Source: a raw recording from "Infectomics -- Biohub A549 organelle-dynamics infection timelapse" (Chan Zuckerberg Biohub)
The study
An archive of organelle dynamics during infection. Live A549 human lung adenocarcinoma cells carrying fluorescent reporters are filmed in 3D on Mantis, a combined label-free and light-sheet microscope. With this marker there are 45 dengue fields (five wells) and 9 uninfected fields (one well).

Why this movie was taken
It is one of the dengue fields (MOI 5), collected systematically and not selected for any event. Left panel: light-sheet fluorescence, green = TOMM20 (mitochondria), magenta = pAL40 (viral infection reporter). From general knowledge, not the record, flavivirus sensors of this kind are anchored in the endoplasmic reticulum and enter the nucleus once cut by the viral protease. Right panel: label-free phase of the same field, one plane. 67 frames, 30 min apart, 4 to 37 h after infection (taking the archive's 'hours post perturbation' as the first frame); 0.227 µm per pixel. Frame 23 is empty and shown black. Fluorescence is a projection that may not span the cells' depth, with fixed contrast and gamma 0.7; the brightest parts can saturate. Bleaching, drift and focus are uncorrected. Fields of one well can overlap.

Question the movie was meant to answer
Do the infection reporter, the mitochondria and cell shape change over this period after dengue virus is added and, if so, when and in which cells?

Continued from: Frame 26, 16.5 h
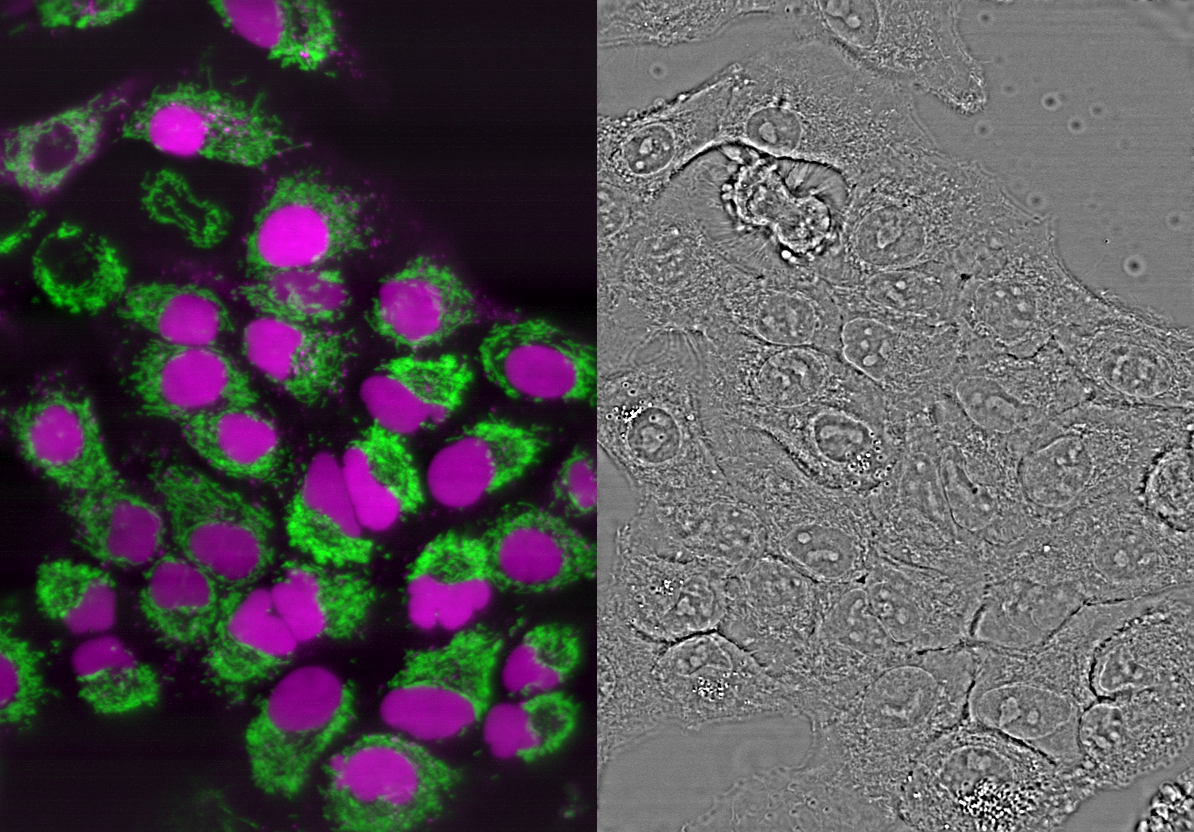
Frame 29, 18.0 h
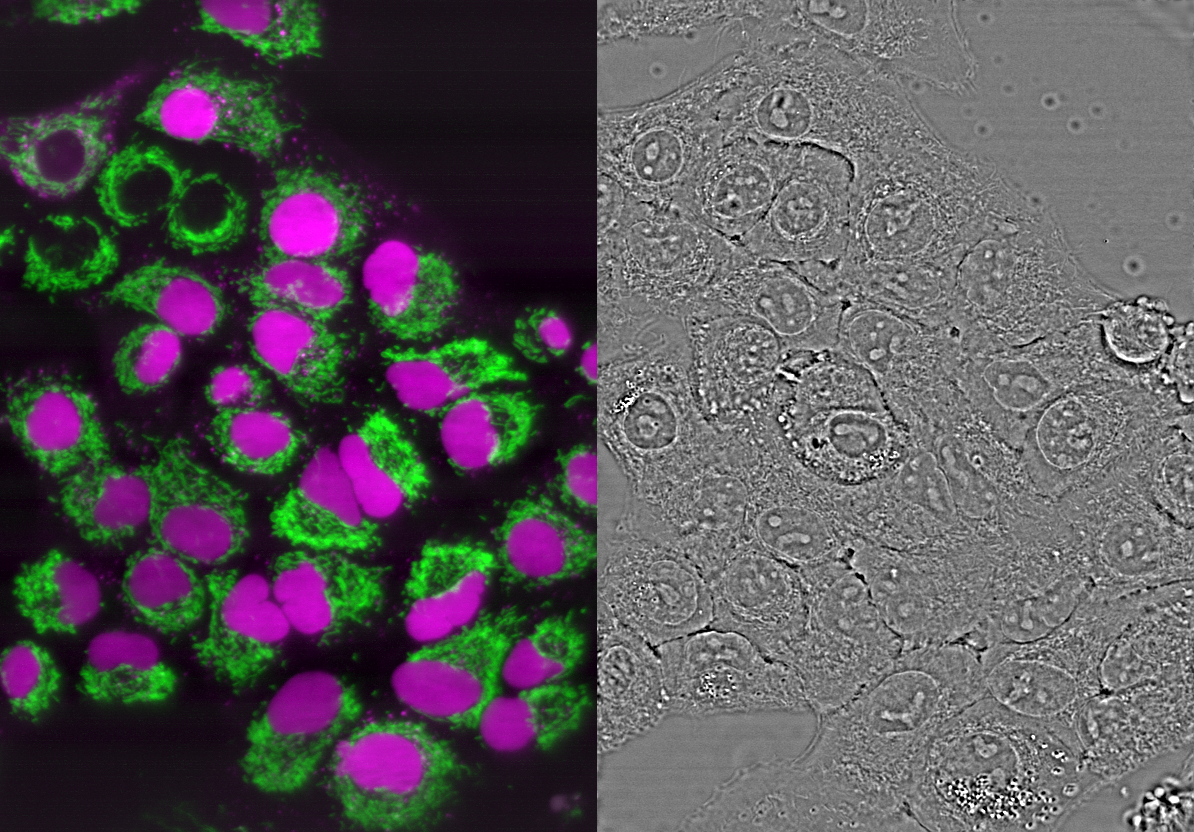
Division moves through the reporter-positive population this interval. A central-left trio cell loses its nuclear reporter by 17 h as the signal spreads dimly through the whole cell, becomes two rounded, blebbing daughters by 17.5 h, and by 18 h both hold bright, small nuclei. The upper-right edge cell, the second responder, follows the same course, as does a lower-left edge cell with one daughter in view. The nuclear pool therefore behaves as soluble protein, released at envelope breakdown and re-imported within about half an hour. That fits cleaved sensor, but re-import alone is not new protease activity.

The blebbing reporter-poor cell did divide: its two respread daughters have intact TOMM20 networks and dark nuclei, ruling out death.

New activation is clearest in the upper dim-nucleus cell's daughters, born near 14 h. Without dividing again, the one at the upper-right margin brightens by about two thirds as its nucleus becomes lobed, and its sister under the upper-middle nucleus rises similarly. The upper-left cell still excludes reporter, and mitochondria remain tubular throughout.

At the lower-right corner a refractile bleb heap lies at the field edge from about 17 h, perhaps the first death, but the cell was too far out of view to know its reporter state.

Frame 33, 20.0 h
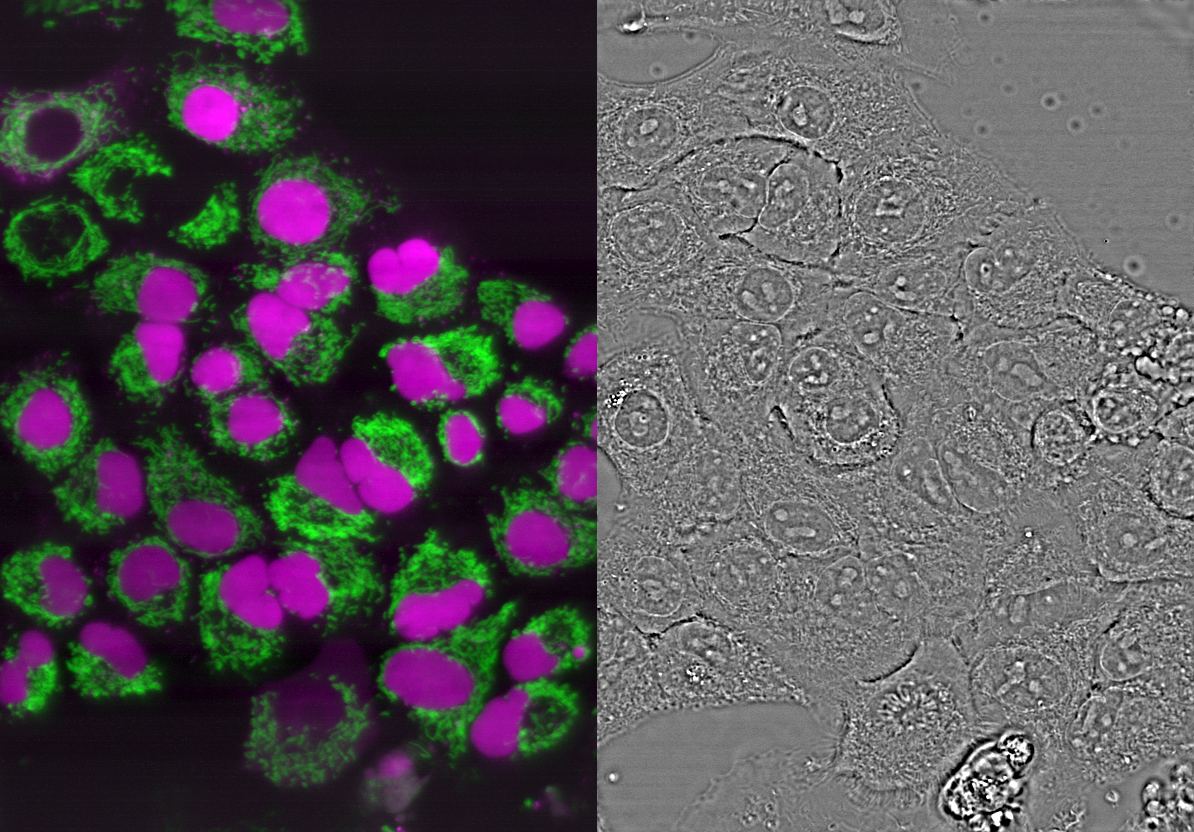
A reporter-positive cell at the lower edge now dies, the first clear death of an activated cell here. Still flat at 18 h, it contracts by 18.5 h with nuclear reporter still bright. By 19 h it has broken into blebs with hazy TOMM20 and leftover reporter clumps, and no daughters emerge by 20 h. Such rapid blebbing suggests apoptosis, in which caspases drive actomyosin contraction. Dengue could be the trigger, but this cell had been packed with refractile droplets since 4 h, before any activation, so older stress may have contributed, and equally bright neighbours survive.

Division continues beside it. The adjacent cell releases its nuclear reporter by 20 h, its chromosomes forming a prometaphase rosette. A right-hand cell disperses reporter at 19 h, separates chromosomes around 19.5 h and has two small daughters with reporter-filled nuclei by 20 h. This is the cell that was compact and blebbed in the first hours, so it recovered fully enough to activate and divide.

The daughter under the upper-middle nucleus keeps gaining nuclear reporter, by about a third since 18 h. The upper-left cell and reporter-poor daughters keep dark nuclei; the daughters' mitochondria shift into side caps, so this polarity does not require visible reporter.

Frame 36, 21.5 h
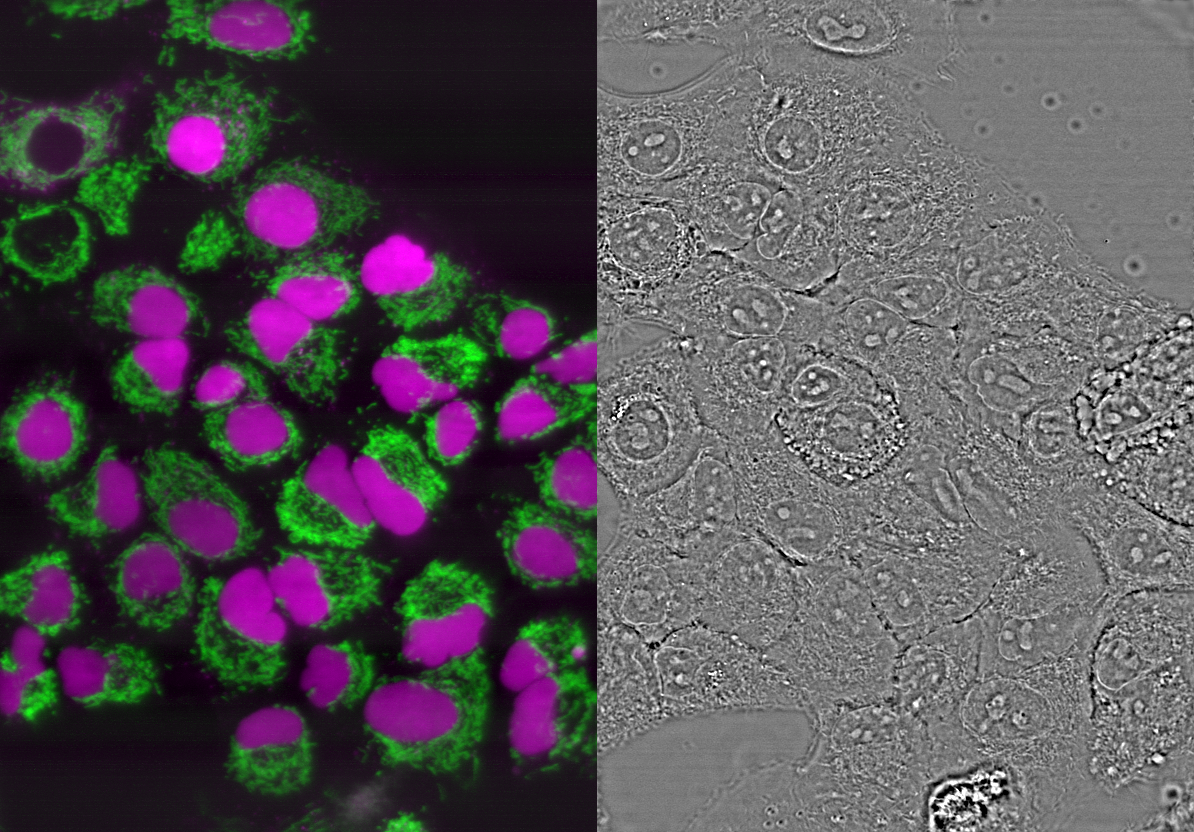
The dengue-exposed cells mostly complete and recover from division this interval, with no clear new reporter activation. The prometaphase cell at the lower edge rounds up by 20.5 h with reporter still dispersed, then by 21 h has split into two daughters with reporter-filled nuclei. By 21.5 h their nuclei are larger and TOMM20 networks sit mainly to one side, again fitting rapid re-import of a soluble pool. The right-hand daughters born before 20 h also enlarge and respread.

The reporter-poor sisters and upper-left cell keep dark nuclei. One dark sister nucleus is lobed while a bright central one becomes smoother, so nuclear shape still does not track activation.

The dead cell shrinks to a compact refractile remnant as its reporter clumps and TOMM20 fade, probably through leakage, degradation or movement out of plane. Granular margins appear around the central pair and a reporter-poor cell at 21.5 h; surface blebbing is possible, but focus could contribute. Mitochondria remain tubular in both reporter-rich and reporter-poor cells.

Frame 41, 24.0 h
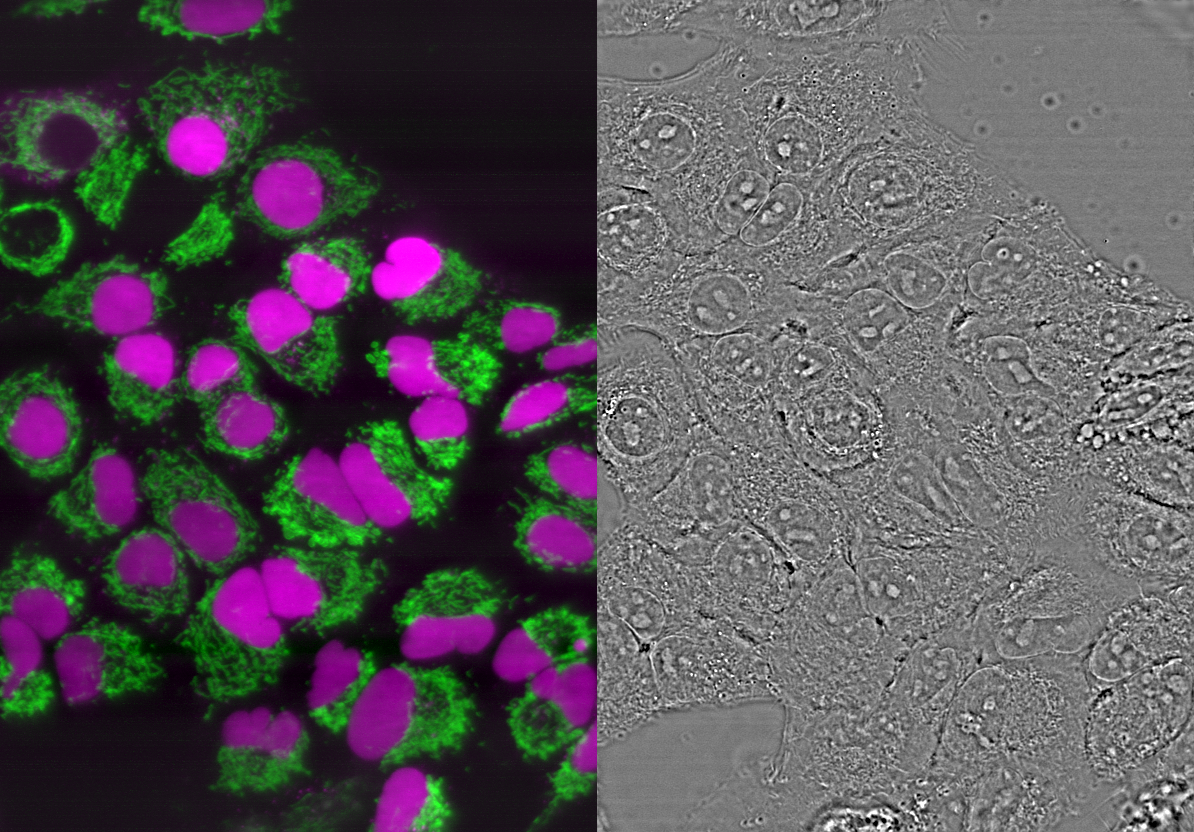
The island pauses between divisions, with no clear new mitosis, and most reporter-rich nuclei hold or slowly lose signal. The exceptions are the two upper daughters born near 14 h: the one at the upper-right margin climbs until it saturates by 23.5 h, and its sister gains about a quarter, while the nearby upper-middle nucleus fades by a fifth. Opposite trends in neighbours argue against focus and suggest that cutting and import continue in this late-activating lineage, whereas a steady or falling pool elsewhere cannot show whether protease still acts. The upper-left cell's nucleus remains darker than its surroundings, and the reporter-poor sisters stay dark.

The granular margins noted at 21.5 h prove reversible. Those around the central pair and the reporter-poor cell at the left edge subside by 23.5 to 24 h as the cells flatten, so they were probably cortical blebbing or edge retraction, not early death. They occurred with and without nuclear reporter.

At the lower edge, a reporter-positive cell moves into the space beside the dead remnant, which shifts aside, suggesting living cells are closing the gap. The saturated nucleus rounds and then becomes notched by 23.5 h without dividing. TOMM20 networks stay tubular, and the dark sisters' one-sided caps spread.

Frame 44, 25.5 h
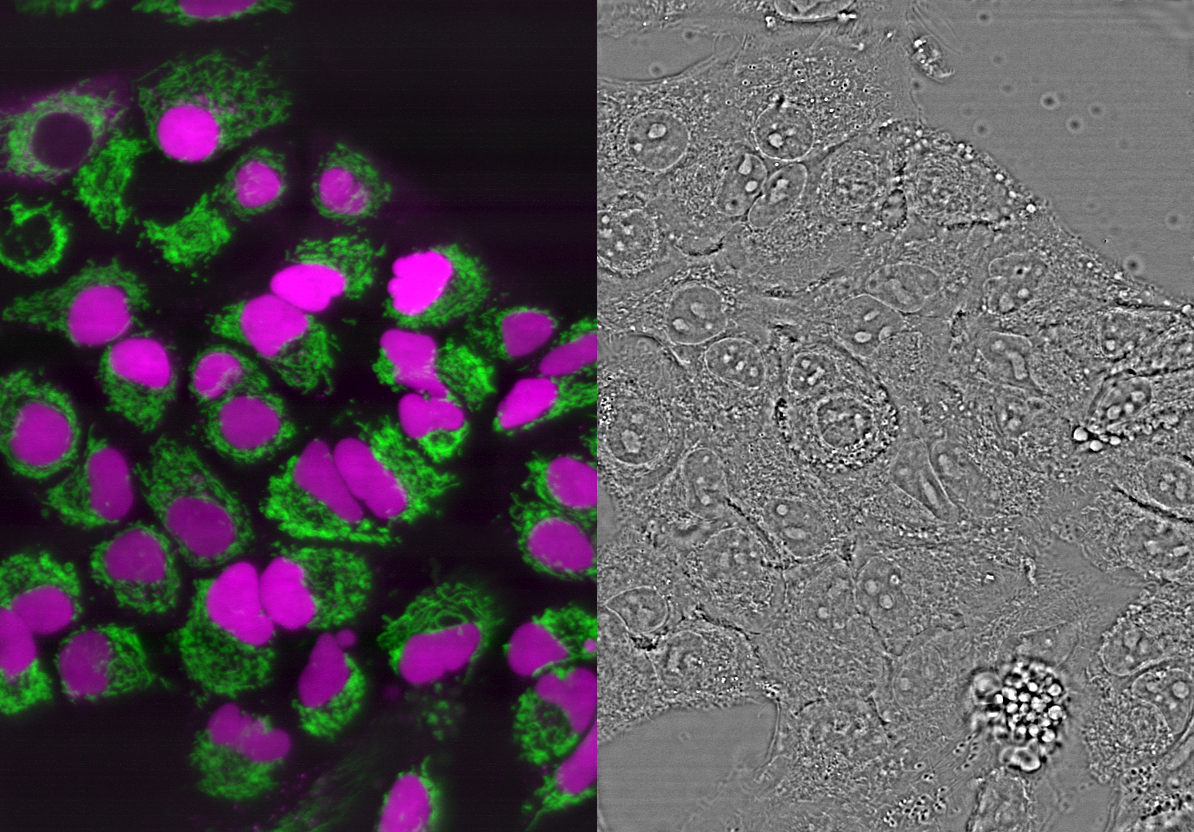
A second reporter-positive cell dies, this time abruptly. The large lower-right cell still has a smooth reporter-filled nucleus and tubular TOMM20 network at 24.5 h. By 25 h it has collapsed into a heap of refractile blebs, leaving only small reporter and TOMM20 fragments; by 25.5 h these are fainter. With no daughters emerging, this looks like apoptosis, perhaps with leakage, although rounding out of the sampled depth could also hide signal. Infection may have triggered it, but brighter neighbours stay flat.

Meanwhile the upper-middle cell at the upper edge divides, about 13 hours after its nucleus began to fill, so long-standing activation still permits mitosis. Its reporter floods the cytoplasm by 24.5 h as the nuclear envelope opens, two blebbing daughters appear by 25 h, and both have refilled their nuclei by 25.5 h while flattening, again fitting re-import of a soluble pool.

Of the two daughters born near 14 h, the one at the upper-right margin becomes more deeply lobed without dividing, its reporter already saturated, and its sister brightens to almost the same level as it changes shape, probably by continued import. Beaded margins return around the central pair. The upper-left and reporter-poor nuclei remain dark.

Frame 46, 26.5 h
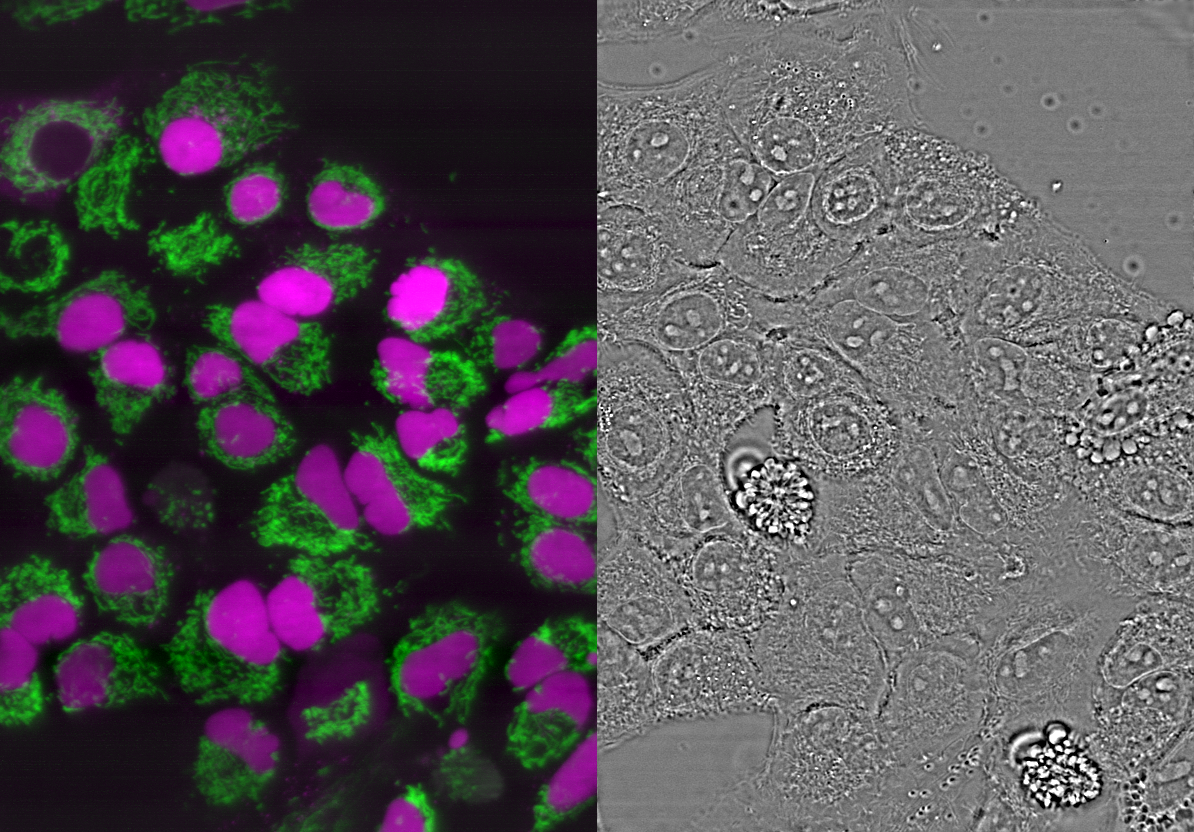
A third reporter-positive cell dies, in the left-centre of the island, keeping late death sporadic rather than island-wide. At 25.5 h it is flat with a tubular TOMM20 network; by 26 h it is a heap of refractile blebs with only punctate TOMM20 and faint reporter, opening a gap beside the central pair. No daughters emerge and the heap compacts by 26.5 h, fitting apoptosis. Its nuclear reporter was only moderate, while brighter neighbours survive, so signal strength does not predict death. The gap then narrows, probably as neighbours spread in.

A lower-middle cell whose nucleus carried a small bud and then stretched loses its nuclear reporter by 26.5 h, spreading it dimly through a still-flat cell. Nuclear rupture at that bud could release the soluble pool; early mitosis is the alternative.

At the right margin, reporter-positive cells bleb increasingly yet keep filled nuclei and TOMM20 networks, so death there is not established. The upper-left and reporter-poor cells stay dark.

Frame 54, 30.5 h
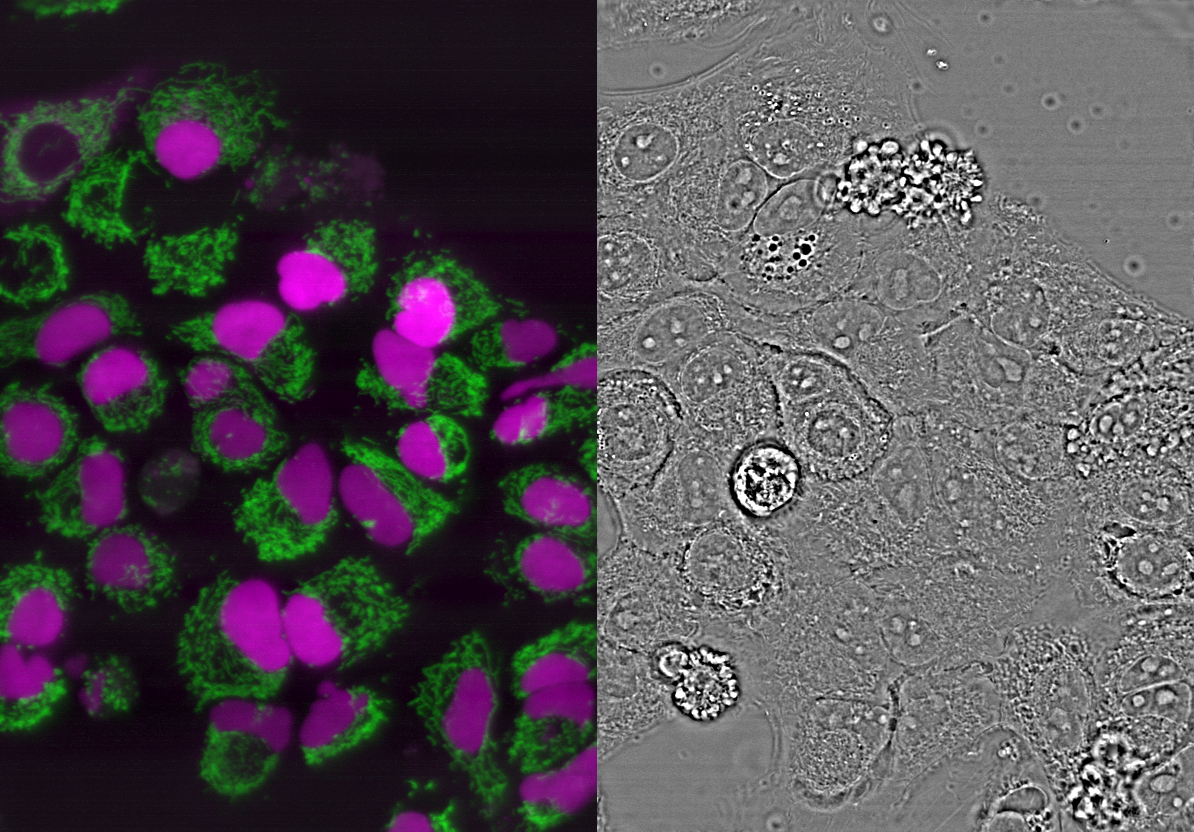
Death is now accelerating among reporter-positive cells: three more collapse by 30.5 h. At the upper edge the two sisters born around 25 h keep filled nuclei and TOMM20 networks until 29 h. One is a bleb heap by 29.5 h; the other, still flat then, contracts at 30 h with its nuclear reporter still in place and is a heap by 30.5 h, leaving hazy reporter and fragmented TOMM20. Dying within about an hour of each other could reflect a shared inherited viral load or death program, or a signal passed by contact. A lower-left cell contracts into blebs by 30 h. These collapses look apoptotic. All deaths followed clearly so far had nuclear reporter, which fits infection, but the dark cells are few and the brightest nuclei survive.

The left-centre corpse becomes a smooth sphere by 28 h, perhaps secondary necrosis as its membrane fails.

The lower-middle cell refills its single nucleus by 27 h without dividing, so rupture and repair explains its 26.5 h loss better than mitosis. A reporter-poor cell beside the dying pair gains large vacuoles or droplets, while its mitochondria stay tubular. No new mitosis or activation is clear.

